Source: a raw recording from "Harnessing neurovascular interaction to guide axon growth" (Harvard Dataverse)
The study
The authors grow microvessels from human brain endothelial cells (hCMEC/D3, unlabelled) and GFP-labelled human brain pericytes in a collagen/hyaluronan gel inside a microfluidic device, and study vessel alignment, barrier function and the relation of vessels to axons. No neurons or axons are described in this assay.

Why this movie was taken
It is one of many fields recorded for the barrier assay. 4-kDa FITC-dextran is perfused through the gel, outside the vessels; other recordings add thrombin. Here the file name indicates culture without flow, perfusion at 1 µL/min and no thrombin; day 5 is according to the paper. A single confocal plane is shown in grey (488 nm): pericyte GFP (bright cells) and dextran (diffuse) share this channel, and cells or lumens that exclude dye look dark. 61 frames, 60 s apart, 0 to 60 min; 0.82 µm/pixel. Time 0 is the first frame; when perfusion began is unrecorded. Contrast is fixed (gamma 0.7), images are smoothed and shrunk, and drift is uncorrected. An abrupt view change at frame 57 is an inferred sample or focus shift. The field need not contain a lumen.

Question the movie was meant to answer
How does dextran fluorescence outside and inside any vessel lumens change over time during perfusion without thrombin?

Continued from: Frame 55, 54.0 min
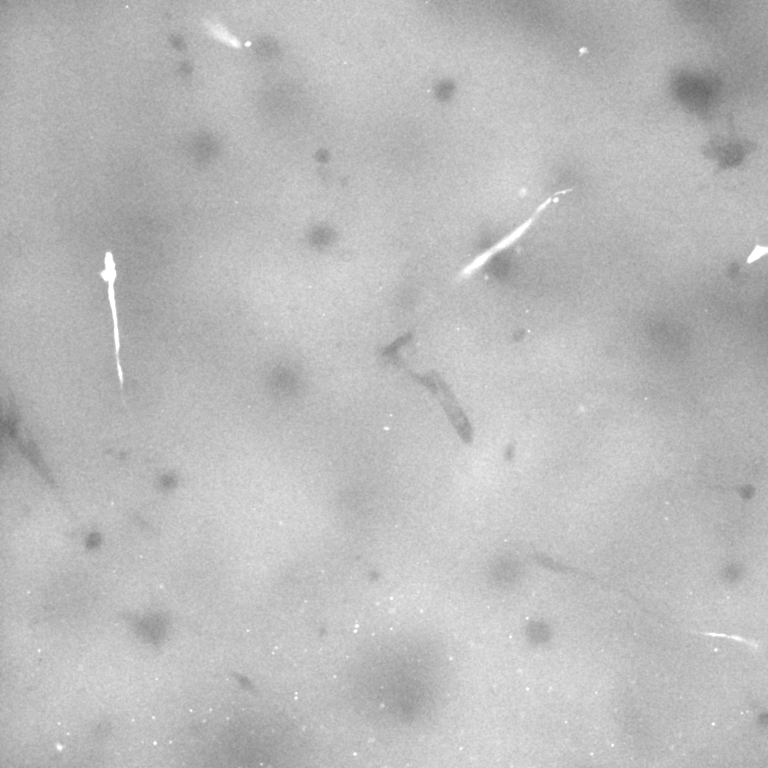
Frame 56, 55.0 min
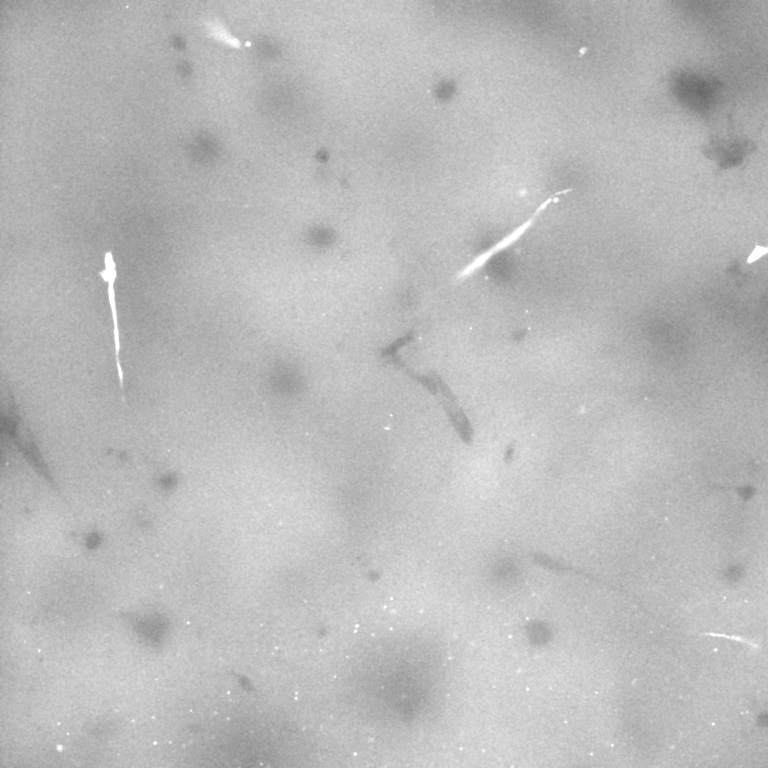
Dextran stays at its plateau, with no gain in the gel over this minute, so supply and spread remain roughly balanced. The rounded dark cells stay unfilled. The central dark segment keeps its paler core between darker edges without obvious brightening. That persistence makes single-frame noise an unlikely cause, but a narrow lumen, vacuoles and a thin cell overlapped by out-of-focus dye all remain possible, so barrier tightness still cannot be judged.

No cell visibly moves or changes shape in this minute. The kinked pericyte's remnant, the fine dark line leading toward it and the left-edge cell's process all keep their contrast, and the spindle and broad pericytes hold their shape. This stability shows that the slow changes of the past half hour have largely stopped, so the culture is steady in this plane.

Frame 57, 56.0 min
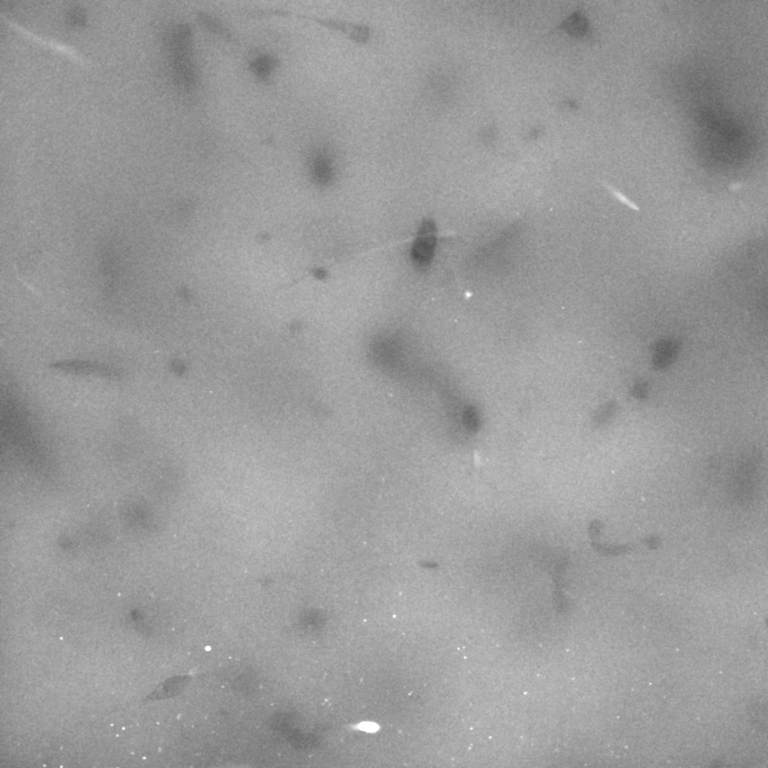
The gel has probably shifted in depth relative to the focal plane, so different cells are now sampled; pericytes did not vanish or new ones grow within a minute. Blurred shadows still lie at the left-edge cell, the central dark chain and the upper-right dark bodies, which fits a focus jump better than a purely sideways move. The dimmer background cannot be read as dextran clearance, because this plane may differ in brightness, and the plateau cannot be followed across the jump.

Dextran is still excluded by cells at this depth, including spindle-shaped, probably endothelial cells with tapering processes. A thin GFP-positive pericyte process crosses an oval dark cell, so the two may touch, though overlap in depth could look the same. The central chain now appears as a blurred band between two darker bodies, probably elongated cells spanning several planes. Its pale core is no longer resolved, and no clear lumen is seen, so barrier function remains untested here.

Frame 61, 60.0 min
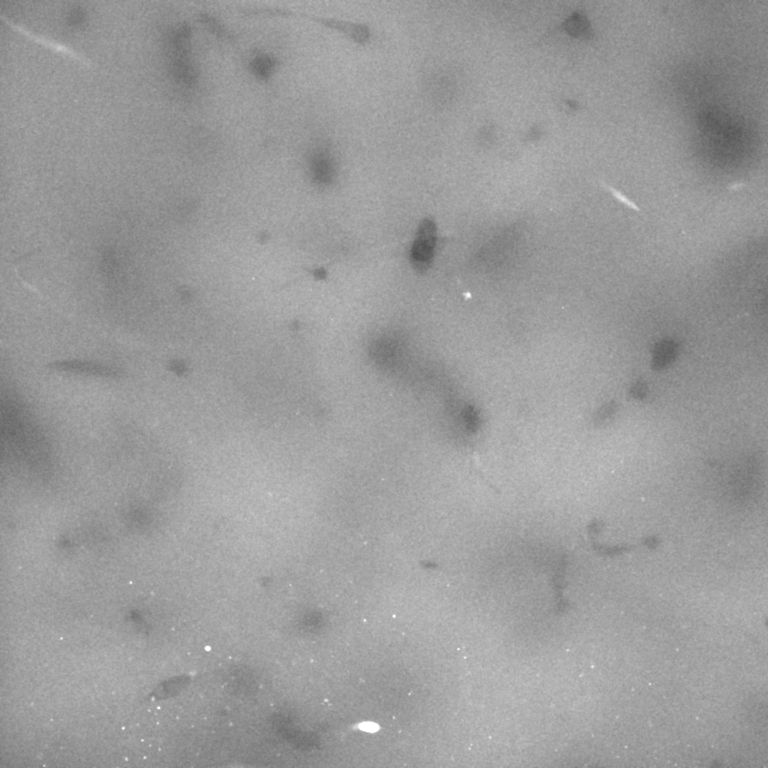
Dextran in the gel holds steady at this new depth, with no clear gain over four minutes. This fits supply and spread staying roughly balanced, although this plane cannot be compared directly with the earlier one. The dark cells remain unfilled and keep their positions, including the oval cell and the tapering, probably endothelial cells, so there is no sign of dye entry or migration.

The thin GFP-positive process crossing the oval cell fades gradually, to roughly half its contrast by 60 minutes, without moving. Over the same interval the GFP-positive stub below the central chain dims, while a fine dye-excluding thread beyond it becomes visible at 60, and the long pericyte process near the upper left sharpens slightly. These mixed changes fit slow focus drift better than retraction and outgrowth. The oval cell stays visible as the process fades, so they may lie at different depths, and contact remains unproven.

The hour therefore records dextran loading the gel toward a plateau, but with no clear lumen it does not test the endothelial barrier.

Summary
In this culture, dye-excluding cells, probably mostly endothelial, sit among sparse GFP pericytes in a gel that dextran is entering. At 0 min the dye is faint and weakest toward the upper right. Loading suddenly quickens at 3 min, in the same minute that the gel is sheared sideways by about 3-6 µm; most of that displacement relaxes at 6 min as the surge ends. A change in perfusion pressure or flow probably caused both. Dye then rises ever more slowly, levelling off at about 44 min. The cells stay darker than the gel, so their membranes largely exclude it.

The kinked pericyte's arm and near strand fade between about 3 and 40 min while its far end sharpens. The spindle and broad pericytes likewise lose signal at a tip as other parts sharpen, mainly from 14 to 40 min. Slow drift through focus explains most of this better than retraction. The dark strand beside the kinked pericyte lies on the path of its original GFP-positive process. The dim part turned dark in step with the rising dye, so it probably stayed in place. At 56 min the focal plane jumps, and later cells cannot be compared directly.

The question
The movie answers this partly. Outside any vessel, dextran reaches half its final level at about 5-7 min, roughly 90% at 27-32 min, and a plateau at about 44 min, with the far upper-right corner still dimmer. Focus drift ends at nearly the same time, so depth may contribute to the late rise. Two other static fields without thrombin were still rising near 57 min, so this timing is not general. The 60 min frame samples another depth, so its lower brightness is not evidence of clearance.

Inside vessels, it gives no clear answer. No walled lumen can be followed, and dark cells show only that cells exclude dye. The pale core in the central segment is ambiguous. The movie therefore shows neither a tight barrier nor a leak, and the baseline needs a field with a confirmed lumen.

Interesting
1. The kinked pericyte's GFP-positive process is replaced by a dark strand along the same path (0, 11, 22, 54 min). For its dim part, contrast inversion by dye is very likely. The once-bright arm also lost GFP signal, by thinning, GFP loss or focus drift, or its place shows an endothelial process it lay along. A membrane dye in a separate channel, with z-stacks, would distinguish these.

2. The gel shears as dextran surges (3-6 min). If perfusion is deforming the matrix, convection carries dye as well as diffusion, and cells feel a brief mechanical load. My confidence in the link is moderate, because it happens once. Logging pump pressure while tracking beads in the gel would test it.

3. The central dark segment has a paler core between darker edges from about 30 to 55 min, with little change after 38. This could be a narrow lumen, vacuoles, which fuse to form lumens in other endothelial cultures [PMC5598984], or a thin cell overlapped by dye. My confidence in a lumen is low. Z-stacks with VE-cadherin or CD31 staining, and a second tracer perfused through any lumen, would test it.

